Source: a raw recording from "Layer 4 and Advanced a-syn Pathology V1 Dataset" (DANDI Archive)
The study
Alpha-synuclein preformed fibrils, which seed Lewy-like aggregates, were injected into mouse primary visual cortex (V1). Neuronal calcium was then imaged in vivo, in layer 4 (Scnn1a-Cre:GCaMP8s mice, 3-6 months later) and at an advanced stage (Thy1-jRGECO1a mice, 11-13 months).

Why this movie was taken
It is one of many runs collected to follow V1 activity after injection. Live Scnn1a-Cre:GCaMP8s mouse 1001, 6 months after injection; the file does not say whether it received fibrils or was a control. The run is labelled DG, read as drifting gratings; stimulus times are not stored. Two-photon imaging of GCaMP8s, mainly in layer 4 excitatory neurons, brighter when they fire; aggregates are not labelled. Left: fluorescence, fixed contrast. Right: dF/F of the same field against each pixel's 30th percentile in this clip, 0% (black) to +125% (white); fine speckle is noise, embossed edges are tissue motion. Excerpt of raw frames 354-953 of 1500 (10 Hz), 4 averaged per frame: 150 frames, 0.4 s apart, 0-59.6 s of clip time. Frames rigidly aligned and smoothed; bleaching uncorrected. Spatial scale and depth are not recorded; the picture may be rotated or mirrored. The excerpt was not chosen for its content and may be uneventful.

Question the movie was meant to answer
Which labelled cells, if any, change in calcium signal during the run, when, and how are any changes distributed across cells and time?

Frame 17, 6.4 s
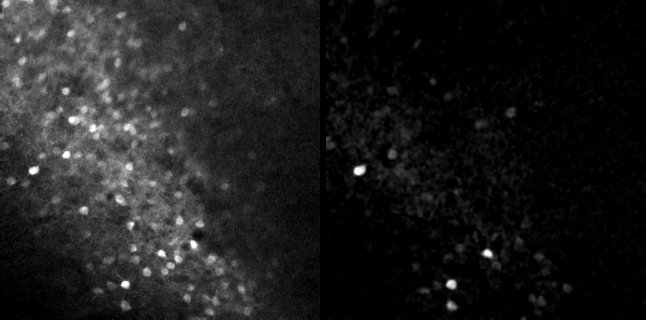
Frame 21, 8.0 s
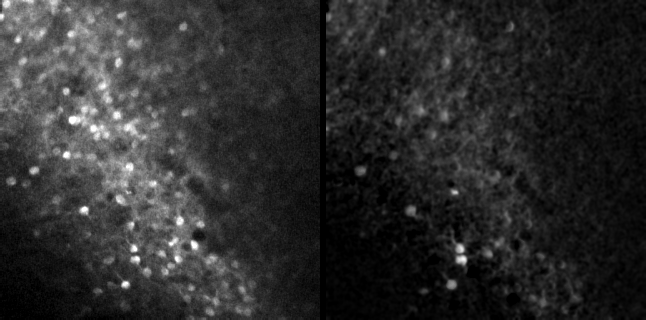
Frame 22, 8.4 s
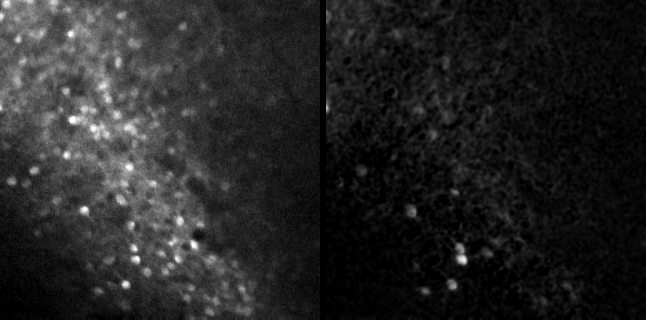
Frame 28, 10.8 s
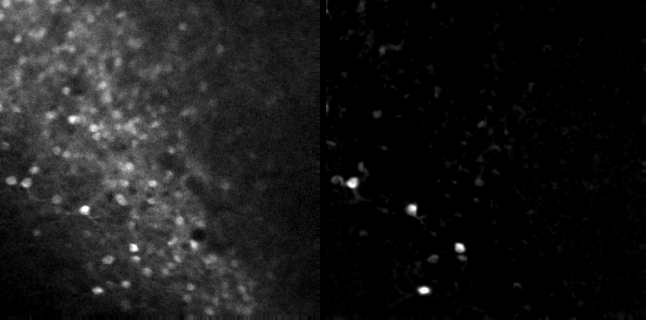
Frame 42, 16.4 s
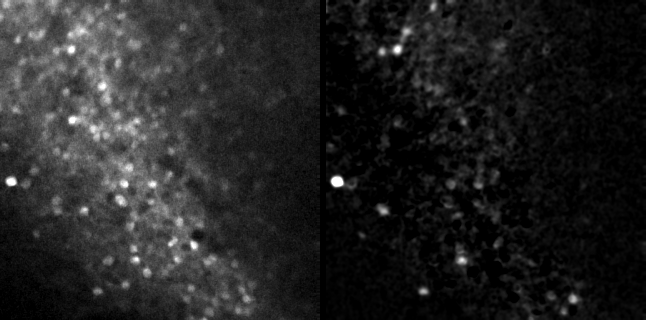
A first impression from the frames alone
Much of one upper-band constellation active near 4.8 s appears to return near 56 s. At 4.8 s and again at 56.0 s, modest signal appears at about five or six closely matching somatic positions, including a cell at the inner side of the band and the marginal soma. The set at 8.0 s, also during a diffuse rise, is clearly different, and most of these cells are quiet around 30-39 s. Recurrence of a specific ensemble after about 51 s could reflect a repeated grating direction or a spontaneous assembly; both are inference. I matched the cells by eye.

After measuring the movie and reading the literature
Weak repeat of a visual-cortex cell pattern
Several visual-cortex cells active near 4.8 s are active again near 56 s, but the match is unexceptional and rests mainly on two or three cells, in a recording with a four-second rhythm that probably, though not provably, follows the repeated gratings.

The first reader saw cells in the labelled band at 4.8 s that seemed to return at 56 s. The cells are real: an overlay shows six to eight coincident somata, and several have transients at both times after local neuropil subtraction. The 8.0 s pattern differs, as stated.

The match is not special. Among 3,089 in-plane frame pairs it ranks at the 94th percentile, and among the 57 pairs at the same lag only at the 74th. Two or three of 179 cells carry most of it, and full focus regression removes it. A lighter correction leaves r=0.23, p=0.001, without allowance for picking the pair by eye. Focus matters because the imaged plane shifted at about 10-16 s and briefly later, dimming many cells. The two compared times share a focal state, which makes them look alike without any firing.

One part is wrong. The cells are not quiet throughout 30-39 s: 36.8 s matches 4.8 s better (r=0.39) than 56 s does. But 36.8 and 56 s hardly resemble each other (0.04), so this is partial overlap, not one constellation returning. The strongest recurrence is another pattern, 6.4 with 58.4 s (0.68).

Why patterns recur could not be tested directly: stimulus times, order and running are not stored. What is seen is a 4-s rhythm in 43 of 179 cells and in neuropil. It ranks first in two of four other grating-labelled movies, is weak in one, unconvincing in one, and absent from the one spontaneous movie. Population similarity follows the same cycle here. Motion does not carry the rhythm, and the identically averaged and encoded spontaneous movie lacks it. Screen light is mostly, not wholly, excluded, since even the darkest pixels carry it. I infer that it is the grating cycle.

Several results go against linking the reported pair to that cycle. It is 0.8 s off 52 s, trial-aligned similarity is only 0.04-0.10, the late somatic peak is broad and weakens with focus regression, and the shift test failed in the other rhythmic movies. Stimulus-locked overlap therefore gets about 55% for this pair, and selection plus focus about 35%.

No source paper was found. Recurring V1 ensembles under gratings are known (PMC8376248), as is near-universal layer 4 responsiveness to gratings (PMC7092962). Treatment is unlabelled, so nothing here bears on synuclein. This is ordinary visual cortex activity with an over-read match.

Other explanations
1. Selection by eye plus shared focus and slow baseline, with no specific ensemble: about 35% as main cause of the claimed pair. For: only 94th percentile of real pairs, 74th at its own lag, carried by 2-3 cells, removed by full focus regression. Against: individual cells have transients at both times; p=0.001 with lighter correction. Full regression over few frames may also remove real activity.
2. Spontaneous assembly independent of the screen: about 7%. For: stimulus order unknown; pair is 0.8 s off cycle. Against: similarity follows a 4-s cycle missing from the spontaneous movie, though that is one movie of another mouse.
3. Neuropil glow, or screen light, leaking into somata: about 3%. For: neuropil and the darkest pixels cycle at 4 s. Against: peaks survive local subtraction; other glow frames (44.8, 48 s) do not match 4.8 s.
4. Running or arousal: not recorded, cannot be tested.
5. Fibril pathology: treatment unlabelled, no identified control; untested.

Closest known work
Nearest: PMC8376248 (opened, selected passages). Ensembles in mouse V1 layer 2/3 recur in spontaneous activity and during repeated 2 s gratings of one orientation; many last weeks. Same: co-active sets recurring in V1 under gratings. Differs: layer 2/3, known stimulus times, many events, no synuclein. Left as new: nothing established.
PMC7092962 (opened, selected passages): about 90% of layer 4 V1 neurons respond to drifting gratings, so repeated co-activation is expected. Differs: single-cell responses, no synuclein.
PMC8643497 (opened, selected passages): fibril-injected mice, layer 2/3 somatosensory cortex, raised whisking-linked activity and correlation. Differs: other area, no gratings.
PMC6971207 (opened, selected passages): layer 4 somatic and neuropil grating responses.
PMC7318612 (abstract only): axial motion artefacts in population imaging, the same kind of confound.

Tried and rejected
Similarity under none/0.7x/1.0x neuropil and none/focus/focus+slow correction: answer depends on correction. Trial-aligned correlations at ten phases: exceed permutation, but include out-of-plane frames and do not single out this pair. Lag-periodicity tests against per-cell shifts: a check crashed after the main movie; main passed in 15 and 33, the other three rhythmic DG movies did not (p about 1). This null keeps each cell's own rhythm and so is a poor test, but these results do not support shared periodicity there. Spectral and cell-count tests used instead. Registration of other 1001 movies failed. A check returned nothing. A fixed eight-direction sequence suggested by the 32 s lag rests on 18 frame pairs and is not claimed.

